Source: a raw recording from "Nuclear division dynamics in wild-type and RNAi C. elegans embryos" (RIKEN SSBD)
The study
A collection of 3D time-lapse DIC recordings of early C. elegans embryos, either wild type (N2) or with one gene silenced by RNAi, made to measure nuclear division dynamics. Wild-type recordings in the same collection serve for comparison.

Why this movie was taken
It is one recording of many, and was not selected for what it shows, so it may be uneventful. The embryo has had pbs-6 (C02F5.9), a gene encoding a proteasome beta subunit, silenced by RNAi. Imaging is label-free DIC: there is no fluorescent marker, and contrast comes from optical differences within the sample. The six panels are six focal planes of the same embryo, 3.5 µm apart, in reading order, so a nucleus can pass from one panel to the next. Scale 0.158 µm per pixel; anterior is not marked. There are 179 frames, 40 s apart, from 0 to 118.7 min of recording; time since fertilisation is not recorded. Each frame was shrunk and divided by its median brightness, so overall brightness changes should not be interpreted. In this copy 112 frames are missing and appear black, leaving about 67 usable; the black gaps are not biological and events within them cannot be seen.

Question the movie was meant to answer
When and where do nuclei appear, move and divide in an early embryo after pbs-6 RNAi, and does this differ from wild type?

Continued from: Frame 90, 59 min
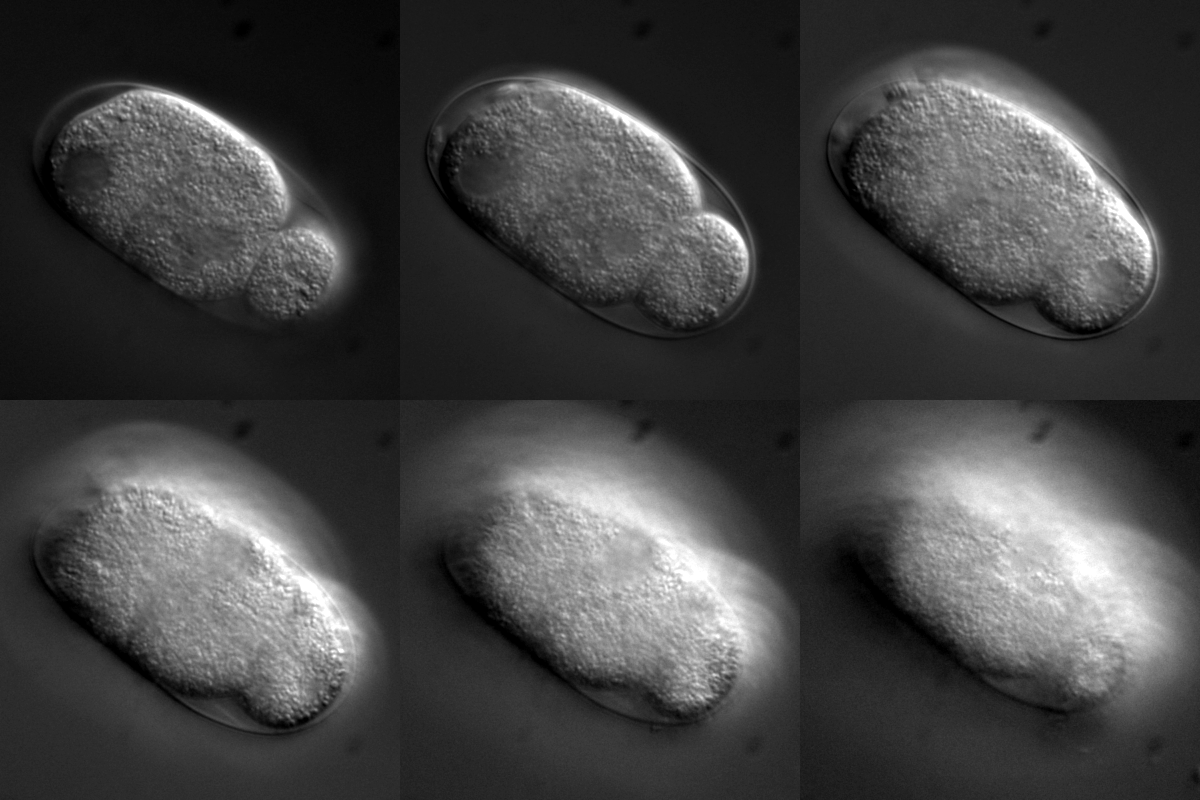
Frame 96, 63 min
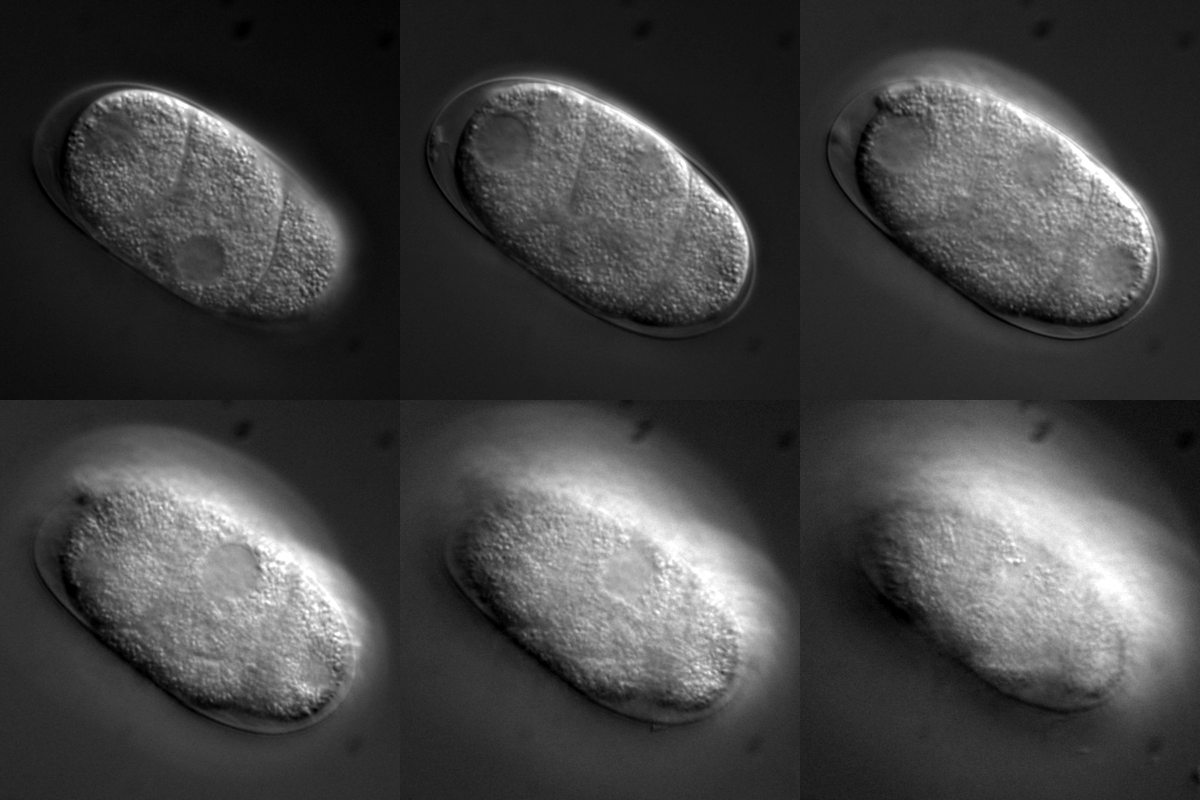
The embryo compacts into a four-cell arrangement while its nuclei continue to mature in interphase. P2 was a rounded bud behind deep clefts at 59 min. By 62 min it has flattened against its neighbours, and by 63 min the remaining dents have smoothed out and the cells share nearly straight boundaries. Relaxing cortical tension after cytokinesis, together with cadherin-based adhesion, probably drives this. The embryo also draws back from the anterior shell pole.

All four nuclei are now distinct. ABa's enlarges and reaches deeper planes, presumably centring within its cell, while ABp's becomes a sharp disc in the deep planes. The EMS nucleus is clearest in the shallowest plane, on the flank opposite ABp, and P2's lies near the posterior cortex. This supports the ABa/ABp assignment and a wild-type-like rhomboid arrangement tilted in depth.

No nucleus has broken down yet, about 13 min after AB cleavage. In wild-type recordings of this collection the AB daughters lose their nuclei about 12 min after AB cleavage, nearly together, so they are slightly late here and due to divide next.

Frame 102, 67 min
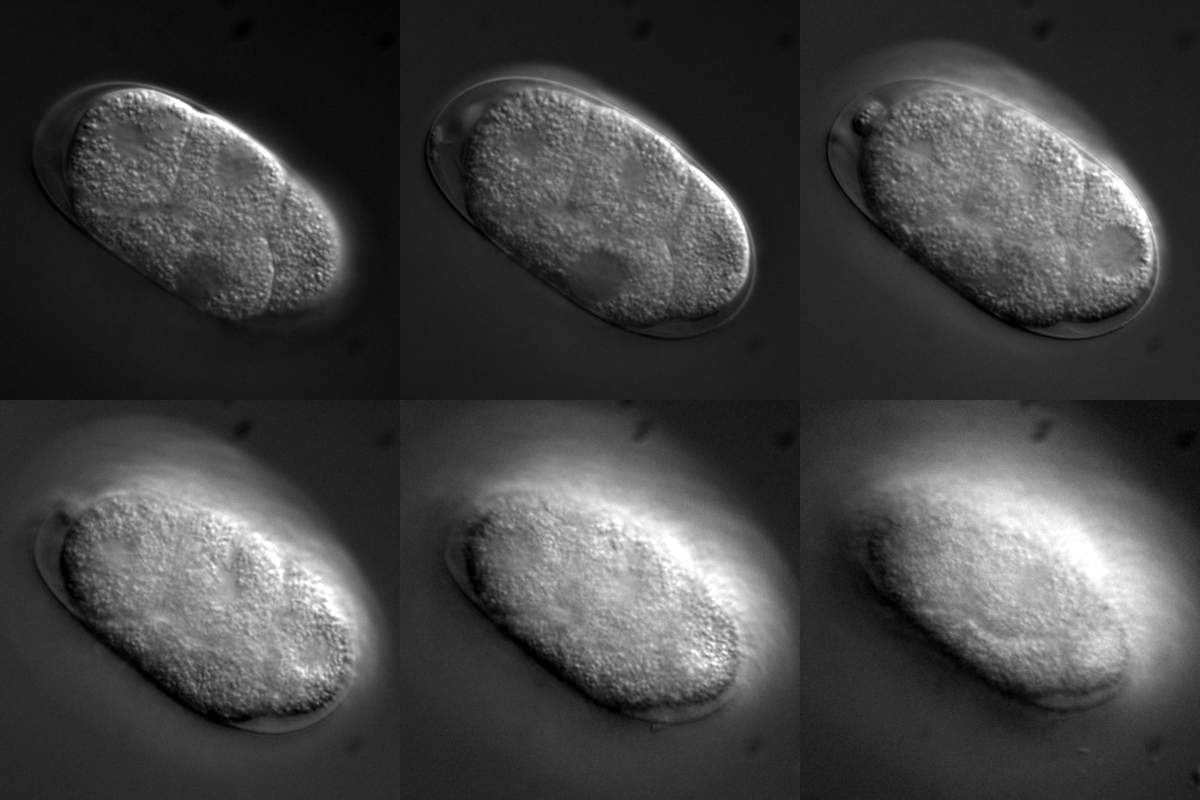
Both AB daughters have entered mitosis, probably nearly together, while EMS and P2 still have nuclei. The large, sharp ABa and ABp nuclei of 63 min are gone from every plane. Small, irregular granule-poor patches replace them, as expected once envelopes break down and granules crowd around a spindle. They are most likely spindle or centrosomal regions, since no new cleavage boundary has appeared. A new clearing in ABp's shallow portion, well above its former nucleus, hints at a spindle tilted through depth, as in wild type, where these cells divide roughly left-right.

P2's nucleus remains a crisp disc. The EMS nucleus is now better seen one plane deeper, looking larger and softer-edged, so it may be centring or nearing mitosis. The notches between EMS and P2 have reopened, and the embryo has drawn farther from the anterior shell, probably because mitotic cells are stiffening and rounding.

AB daughters leading EMS and P2 is the wild-type order. At about 17 min after AB cleavage they have not yet visibly cleaved, whereas in wild-type recordings of this collection cleavage follows in 13 to 14 min, so the four-cell cycle is lengthened too.

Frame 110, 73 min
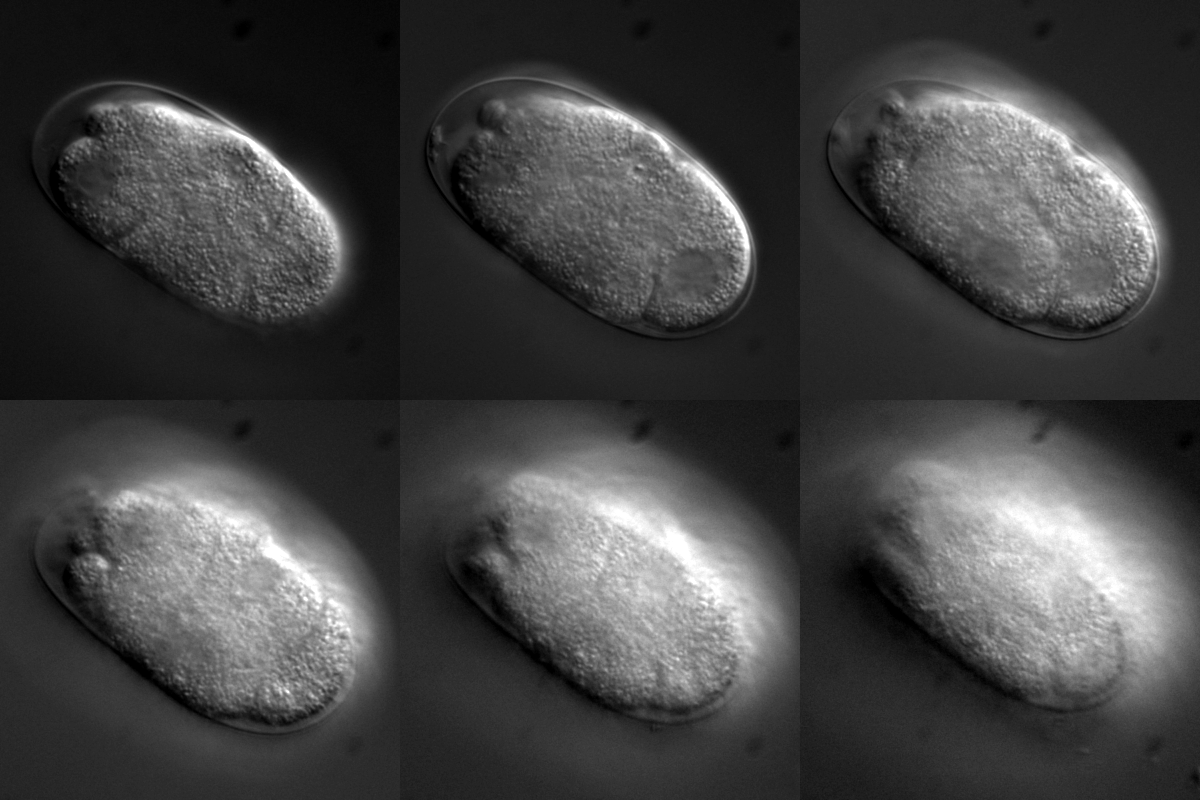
ABa has probably completed nuclear division, making daughters at different depths, while P2 remains in interphase. A new granule-poor patch sits near the anterior pole in the shallowest plane, and a fainter one lies across the anterior end in the deeper planes. They are probably re-forming ABal and ABar nuclei, supporting the depth-tilted spindle suspected at 67 min. ABp's daughters cannot be separated clearly, so a six-cell count is likely but unproven.

The anterior surface, smooth at 67 min apart from one polar body, has become notched and carries several new rounded bulges beside that body. They are probably cytokinetic blebs driven by cortical actomyosin tension; small anterior bulges also follow this division in a wild-type recording of this collection.

P2's nucleus is now clearest one plane shallower, while the former EMS disc is gone and a broad clearing lies deeper, in front of P2. It may be EMS's nucleus or spindle. These opposite depth shifts suggest the embryo rolled within its shell, as often accompanies AB divisions in wild type. P2 still lags. The AB daughters took roughly 17 to 23 min from AB cleavage to divide, longer than the 13 to 14 min of wild type.

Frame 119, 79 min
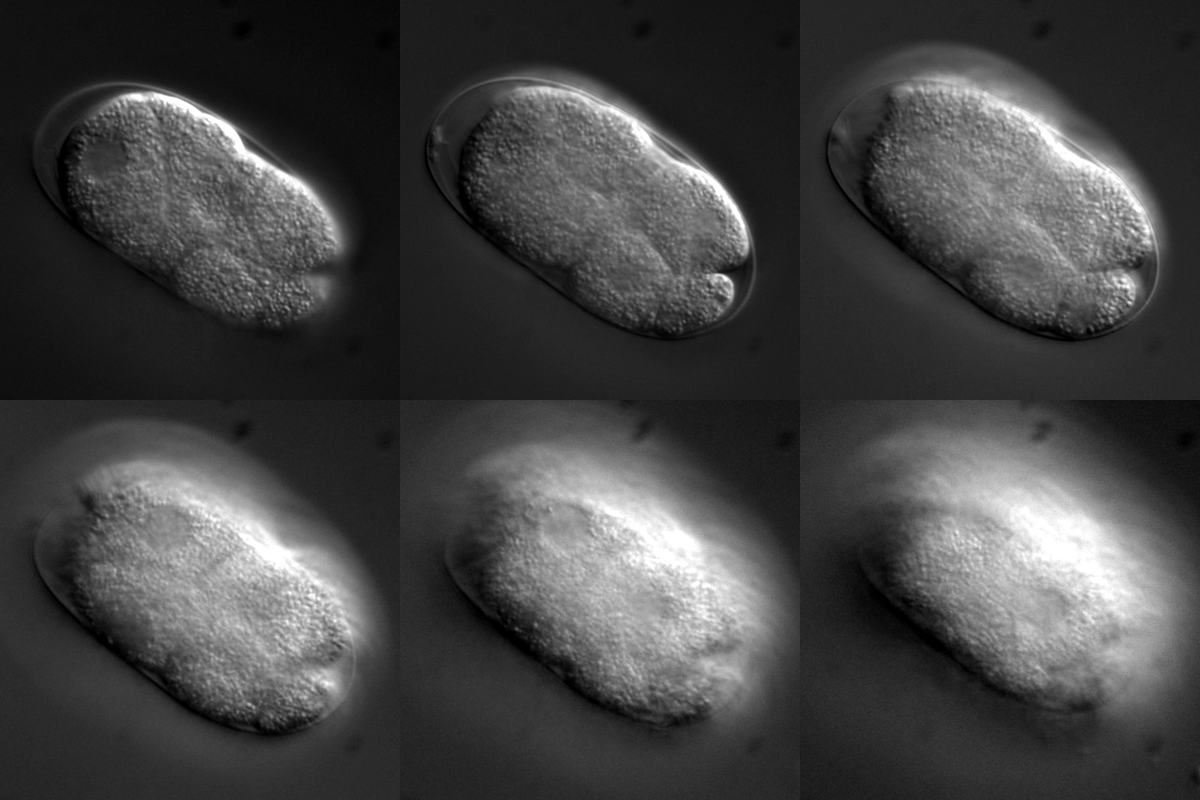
P2 has left interphase and is probably completing its division. Its nucleus was still present but softer-edged at 75 min and is gone by 79 min, when a deep cleft splits the posterior pole into a larger lobe and a smaller one. These fit C and P3, the unequal daughters made in wild type. EMS probably divided too: a lens-shaped cell with a clear centre now lies just ahead of the small lobe, where E would be expected, but MS is not separable and the cleavage itself fell in the gap.

ABa's division is now better supported. Its shallow and deep daughters carry sharp nuclei, with a boundary behind the shallow one. A fainter deep clearing farther back is probably an ABp daughter's nucleus. Most anterior bulges have been reabsorbed, fitting transient cytokinetic blebs, and only the polar body remains there.

The embryo is therefore approaching eight cells. P2 divided about 21 to 26 min after P1, against 17 to 18 min in wild-type recordings of this collection, so the germline lineage is slowed much as the AB lineage is. The order of divisions is unchanged.

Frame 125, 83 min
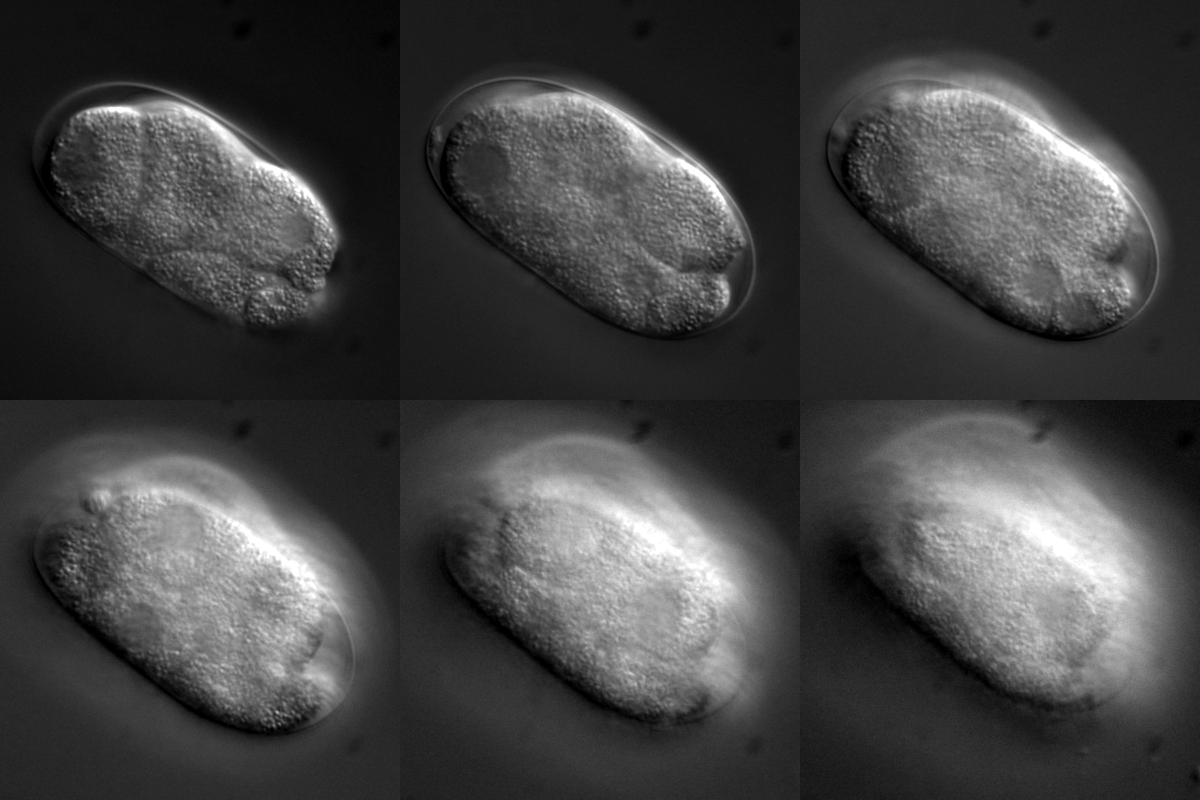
The embryo has settled into interphase at about the eight-cell stage, and its newest nuclei are re-forming. A distinct disc now lies in the presumed E cell, against P3, where a vague clearing lay at 79 min, and another appears in the larger posterior lobe, supporting its identity as C. Both therefore probably left mitosis, again consistent with enough proteasome activity to destroy cyclin B. The E–P3 boundary sharpens by 80 min, probably as the membranes straighten. A faint deeper patch ahead of E could be the MS nucleus, but P3's nucleus is indistinct, so eight cells remain likely rather than counted.

The AB-derived nuclei persist, and the deep posterior one, probably ABp-derived, enlarges steadily. None has broken down 51 min after the first furrow, by which time the AB cells of wild-type recordings in this collection have been through this next division for about 10 min.

Mostly after 80 min, the embryo fills the anterior shell space and draws back posteriorly, while the shallow ABa daughter's nucleus appears one plane deeper. Cell repacking or rolling probably explains this.

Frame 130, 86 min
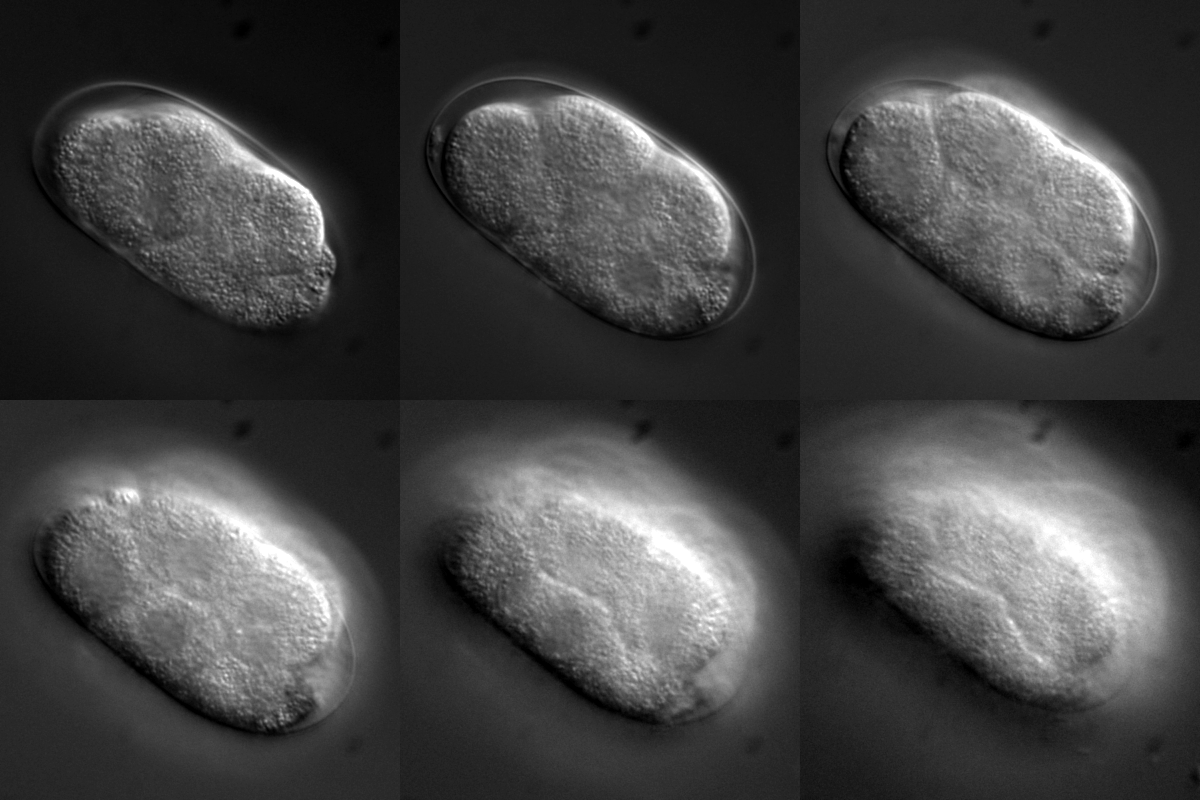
The embryo has repacked at about the eight-cell stage, and its cells have changed depth together, so it has probably rolled within the shell. The anterior ABa daughter's nucleus, sharp in the shallowest planes at 83 min, is replaced by a softer disc two planes deeper. E's probable nucleus stays near P3 and now also reaches a shallower plane.

MS is the clearest gain: the faint patch ahead of E has become a distinct disc in a cell bounded in the deep planes by a long, curved membrane, probably its contact with AB-derived cells. This supports the earlier guess that EMS divided. The cleft between C and P3 has largely flattened, probably through adhesion.

The deep ABp-derived nucleus has blurred, and the AB-side cells bulge with fresh notches between them. They may be rounding into their next mitosis, but rolling could also hide nuclei, and no new cleavage is clear. In wild-type recordings of this collection these cells cleave 40 to 42 min after the first furrow; here 54 min have passed, so the accumulated lag is now plain, although its cause is not shown.

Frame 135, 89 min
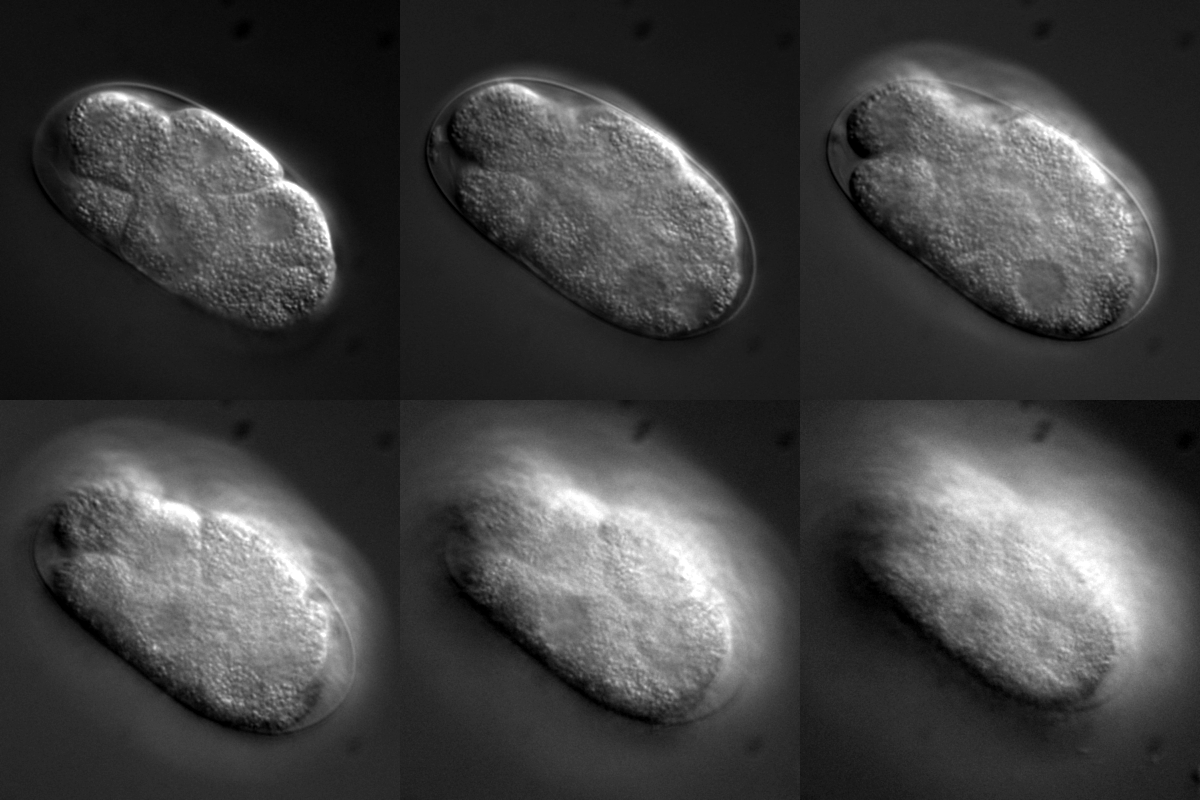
The AB lineage has gone through another mitosis, taking the embryo toward twelve cells (eight AB-derived plus MS, E, C and P3). The AB-side cells were still broad, with few distinct nuclei, at 87 min. By 89 min a deep cleft separates two rounded anterior cells, and new boundaries partition the shallow and deep AB territory. Faint clearings in the smaller shallow cells are probably daughter nuclei re-forming. This supports reading the earlier blurring and bulging as mitotic entry, although not every daughter can be counted.

The posterior lineages lag, as in wild type. E's nucleus is larger and crisper, C's probable nucleus is now a clear disc in the shallowest plane, and a softer deep disc probably marks MS, so these cells remain in interphase. The AB cells cleaved about 56 min after the first furrow, against 40 to 42 min in wild-type recordings of this collection: the order is kept, but the pace is about 1.4 times slower.

A small protrusion between C and P3 rounds up at 87 min and is gone by 89 min, probably a retracted cortical bleb, though a displaced polar body is possible. The long curved membrane beside MS is also lost, fitting AB cells repacking around it.

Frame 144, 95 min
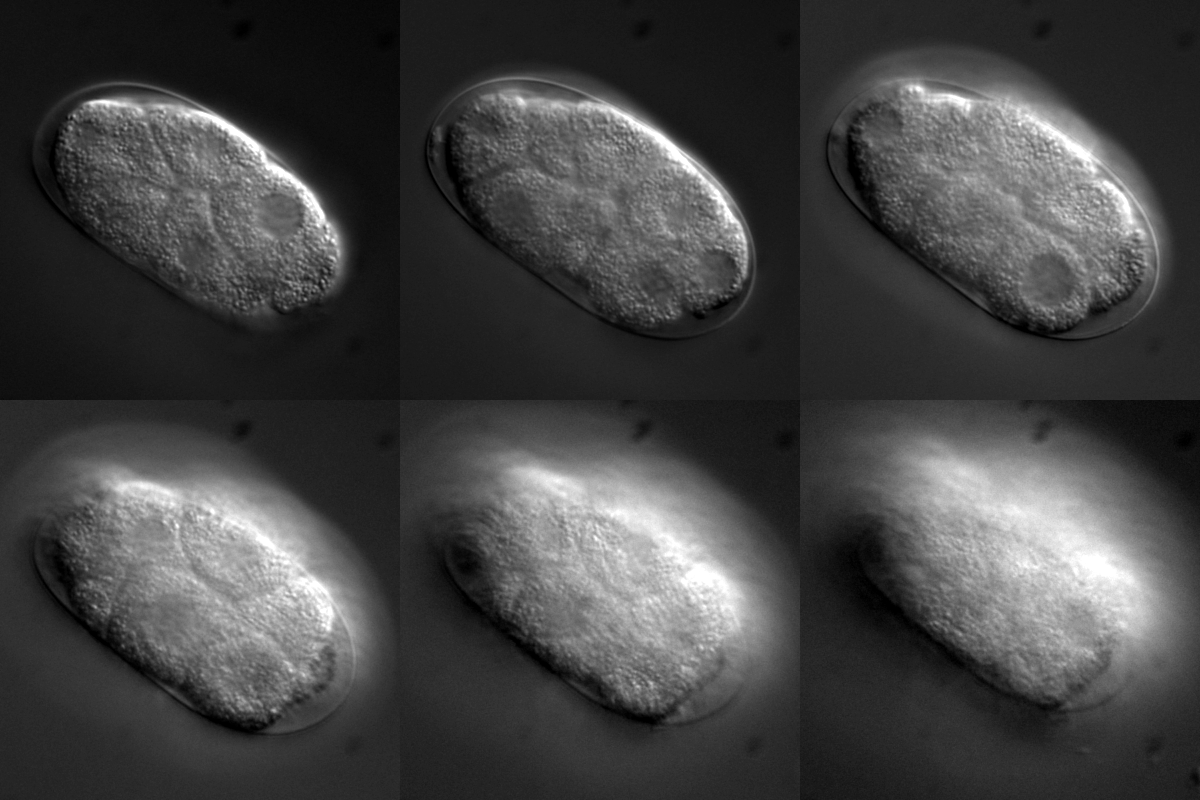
The AB descendants have finished mitosis and are in interphase at about the twelve-cell stage. Faint clearings at 89 min become nuclear discs by 91 to 92 min, notably in the shallow cell ahead of C and in its neighbour toward the opposite flank. This supports the AB round proposed earlier, though not every cell can be counted. The deep anterior cleft shallows from 91 min and is nearly gone by 95 min, leaving cells pressed along straighter boundaries, probably through cortical relaxation and cadherin adhesion. Small anterior bulges at 92 min are transient, perhaps blebs.

C and E remain undivided, and their nuclei look larger and crisper. A separate disc at the posterior pole, seen from 91 min, is probably P3's previously indistinct nucleus. MS's probable nucleus is sharp at 91 min but softens into a broad clearing by 95 min, which could mean mitotic entry or a depth shift.

A small notch opens beside P3 by 95 min without a clear division. MS and E would divide next in wild type, so no delay is established.

